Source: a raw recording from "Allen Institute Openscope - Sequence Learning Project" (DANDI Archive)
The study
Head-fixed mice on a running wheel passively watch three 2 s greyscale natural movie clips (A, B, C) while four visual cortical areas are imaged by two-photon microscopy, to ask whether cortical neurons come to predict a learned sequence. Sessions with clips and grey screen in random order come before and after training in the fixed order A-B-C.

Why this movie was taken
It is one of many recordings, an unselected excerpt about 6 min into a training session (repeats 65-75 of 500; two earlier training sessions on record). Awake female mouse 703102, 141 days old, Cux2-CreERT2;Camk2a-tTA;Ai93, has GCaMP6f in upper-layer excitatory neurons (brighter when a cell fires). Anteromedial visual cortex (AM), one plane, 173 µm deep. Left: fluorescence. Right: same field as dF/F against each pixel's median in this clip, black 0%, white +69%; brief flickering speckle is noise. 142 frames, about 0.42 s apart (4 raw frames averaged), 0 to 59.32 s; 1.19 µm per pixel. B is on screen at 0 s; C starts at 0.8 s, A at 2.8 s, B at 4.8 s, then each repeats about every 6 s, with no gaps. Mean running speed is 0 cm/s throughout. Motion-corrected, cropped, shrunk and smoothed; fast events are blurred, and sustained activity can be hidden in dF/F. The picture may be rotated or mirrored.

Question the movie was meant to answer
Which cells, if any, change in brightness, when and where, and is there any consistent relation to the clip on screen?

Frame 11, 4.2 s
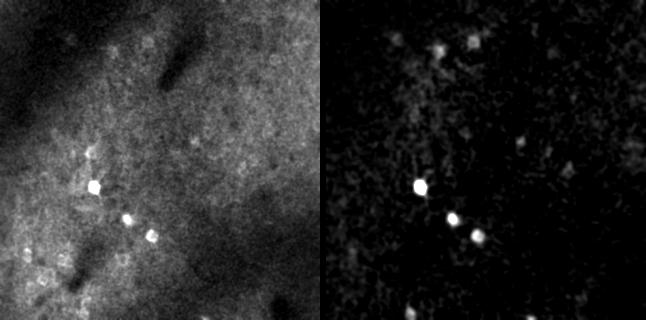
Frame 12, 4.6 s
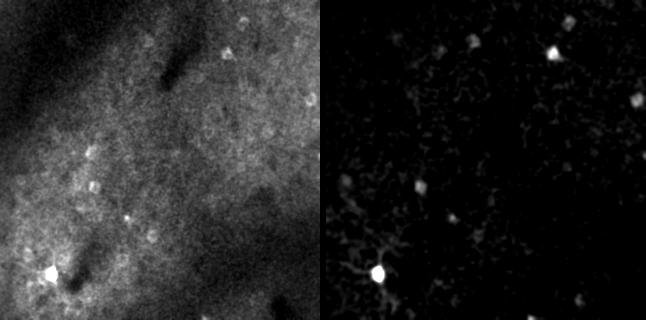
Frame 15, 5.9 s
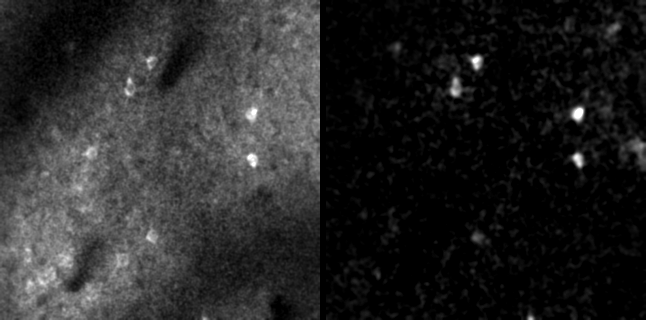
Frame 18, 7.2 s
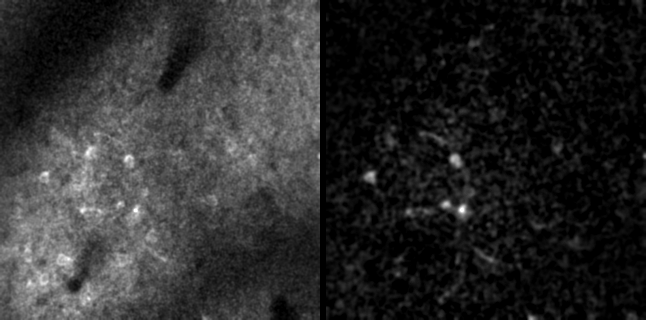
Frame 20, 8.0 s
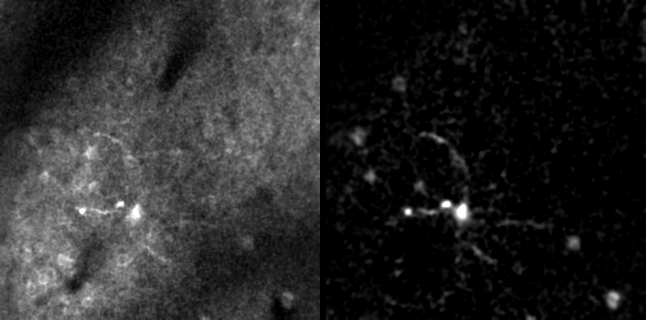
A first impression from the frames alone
Mid-A neuron is perfectly reliable in the fixed order but was less reliable in the random session, unlike the late-A neuron it precedes. Seen: the mid-A neuron fires on ten of ten A clips and the late-A neuron starts about one 0.4 s step later on ten of ten. From the summary's comparison session: at matching positions the mid-A cell answered about four of seven A clips in random order, while the late-A cell answered seven of seven. Inference: the mid-A cell's gain may depend on sequence context (for example C reliably preceding A), whereas the late-A cell follows A's content. The late-A cell firing on every random A while the mid-A cell missed some would argue against a simple obligatory relay from one to the other. Seven trials, a week's gap and matching by position make this only suggestive.

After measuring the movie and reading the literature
Cell's skipped clips also occur in fixed order
One visual-cortex cell answered a film clip on ten of ten showings in one fixed-order session but four of seven in a later random-order session; because it was also weak on three of ten showings in an earlier fixed-order session, while a second cell kept answering, fixed order does not guarantee its response, and whether order matters at all remains untested.

What could not be tested comes first. Mid-A's response to A after C, A, B and grey over many random trials, random sessions before training, pupil size and the authors' ROI masks were unavailable. Order therefore cannot be separated here from day, plane or state.

In the main session two neurons of anteromedial cortex fire at fixed moments of clip A: mid-A on 10 of 10 showings, late-A a little later on 10 of 10. Registering the images places both on active somata a week later. In random order mid-A answers 4 of 7 A clips, or 2-4 depending on ROI placement, and late-A 7 of 7, or 5-7. The reader's observation stands.

Its interpretation is weakened by another fixed-order session of the same mouse. A always follows C there, yet mid-A gives 7 clear and 3 weak responses. Late-A is seen on 10 of 10 at a 4 SD threshold with the best ROI, but it is dim and fails at 5 SD for some placements, so its steadiness is less secure there. Fixed order is not sufficient for a strong mid-A response, and two clear responses after B show that C is not necessary. Pooled, 17/20 fixed versus 4/7 random gives p=0.29; numbers this small do not exclude an order effect. The largest random response with a known predecessor followed C, which has a chance of one in six. Six cells reliable in the main session had median hit rates of 0.42 in the other fixed session and 0.37 in random order: no general advantage of fixed order.

I favour cell-specific gain variability. Its cause is unknown. On day 136 mid-A tracked running (rho 0.87, partial 0.75 after trial order and local image match), but only 2 of 7 reliable cells exceeded 0.75, near-stationary trials still ranged from 0.12 to 0.52, and neither main nor random session contains appreciable running. Whole-frame image match also correlated with mid-A strength (-0.81), although the local match did not significantly. Arousal is inference.

The argument against an obligatory relay holds for these two cells: late-A fires on time when mid-A is near baseline, and neither amplitudes nor latencies are significantly coupled. Unseen single spikes remain possible.

Averaging and display clipping would not delete responses on selected trials, but one-minute excerpts may misrepresent a session. Gain that changes while timing holds is known for V1 movie responses (PMC8397750); state-dependent reliability including AM is known (PMC8967903). What is left as new is a two-cell example in AM during sequence training.

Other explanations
1. Sequence-context gain (first reader; C before A boosts mid-A): about 15%. For: the one C-preceded random A gave the largest random response (0.50); first of six known-predecessor trials has chance 1/6. 10/10 versus 4/7, Fisher p=0.051. If the pooled fixed rate (17/20) held in random order, 4/7 or fewer has probability 0.07. Against: three weak C-preceded trials; clear B-preceded responses; pooled 17/20 versus 4/7 p=0.29; day-136 7/10 versus 4/7 p=0.64. These small tests do not exclude an effect.

2. Imaging plane, cell mismatch or signal quality: about 13%. For: depths 173, 167, 187 um; only moderate local registration at mid-A; counts of 2-4/7 by ROI placement; whole-frame template match correlated with mid-A strength on day 136 (rho -0.81, p=0.005). Against: soma at the matched place, large events on some trials, local match not significantly related to strength (-0.45, p=0.19 on day 136; 0.04 in random).

3. Short-term adaptation or stimulus history other than C: about 7% as main cause. For: A-after-A gave 0.05 (one trial). Against: B-preceded A clips gave both a miss (0.05) and two hits.

4. Obligatory relay from mid-A to late-A: not supported. Late-A fires at its usual time when mid-A is near baseline (random, 12.8 and 34.8 s) and on the three weak fixed-order trials (0.12-0.20). Amplitudes are not significantly correlated (rho 0.15, 0.18, 0.39) nor latencies (-0.49, -0.03, -0.06). Single unseen mid-A spikes cannot be excluded, and amplitudes in main are clipped.

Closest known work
PMC8397750 (opened, passages), the nearest: mouse V1 responses to repeated natural movies are episodes stable in time but unstable in gain across weeks, even between episodes of one neuron. Same: fixed time in the clip, changing gain over days, different for different cells. Differs: V1, no fixed-order training. Left as new: only an example of two cells in AM during sequence training.

PMC8967903 (opened, passages): running raises single-neuron reliability across Allen visual areas including AM, with diverse running tuning across cells. Differs: its reliability analysis used gratings and populations.

PMC9481246 (opened, passages): behavioural variability changes similarity of responses to a repeated natural movie and can be mistaken for drift. Differs: Neuropixels, population level.

PMC10849505 (opened, passages): mouse V1 layer 2/3 trained on ABCD; no significant prediction-error responses to unexpected substitutions. Differs: V1, other stimuli.

PMC8397766 (abstract only): V1 responses to naturalistic movies drift over sessions.

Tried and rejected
Position-only matching was replaced by image registration, which kept the first reader's pairing. ROI offsets: mid-A stays 10/10 in main but varies 2-4/7 in random; late-A on day 136 is fragile at 5 SD. Population loss of reliability in random order: an earlier median of 0.08 (n=8) included two failed registrations; the valid n=6 gives 0.42 fixed versus 0.37 random, so no general loss is claimed. Running as the explanation of main versus random: rejected, both are about 0 cm/s. Relay: not supported. Processing: 4-frame averaging, smoothing and display clipping can blur timing and cap peaks, but would not remove a 0.2-0.7 event from some A clips only. Excerpting is a real concern: one minute from a 50-minute block or a long random session may not represent it, and could by itself give 10/10 in one excerpt and 7/10 in another. dF/F panel effects were avoided by measuring the fluorescence panel. A check returned nothing and was rerun as a check. A single-frame second mid-A event (0.40) 2.5 s after the A at 50.9 s was not pursued.

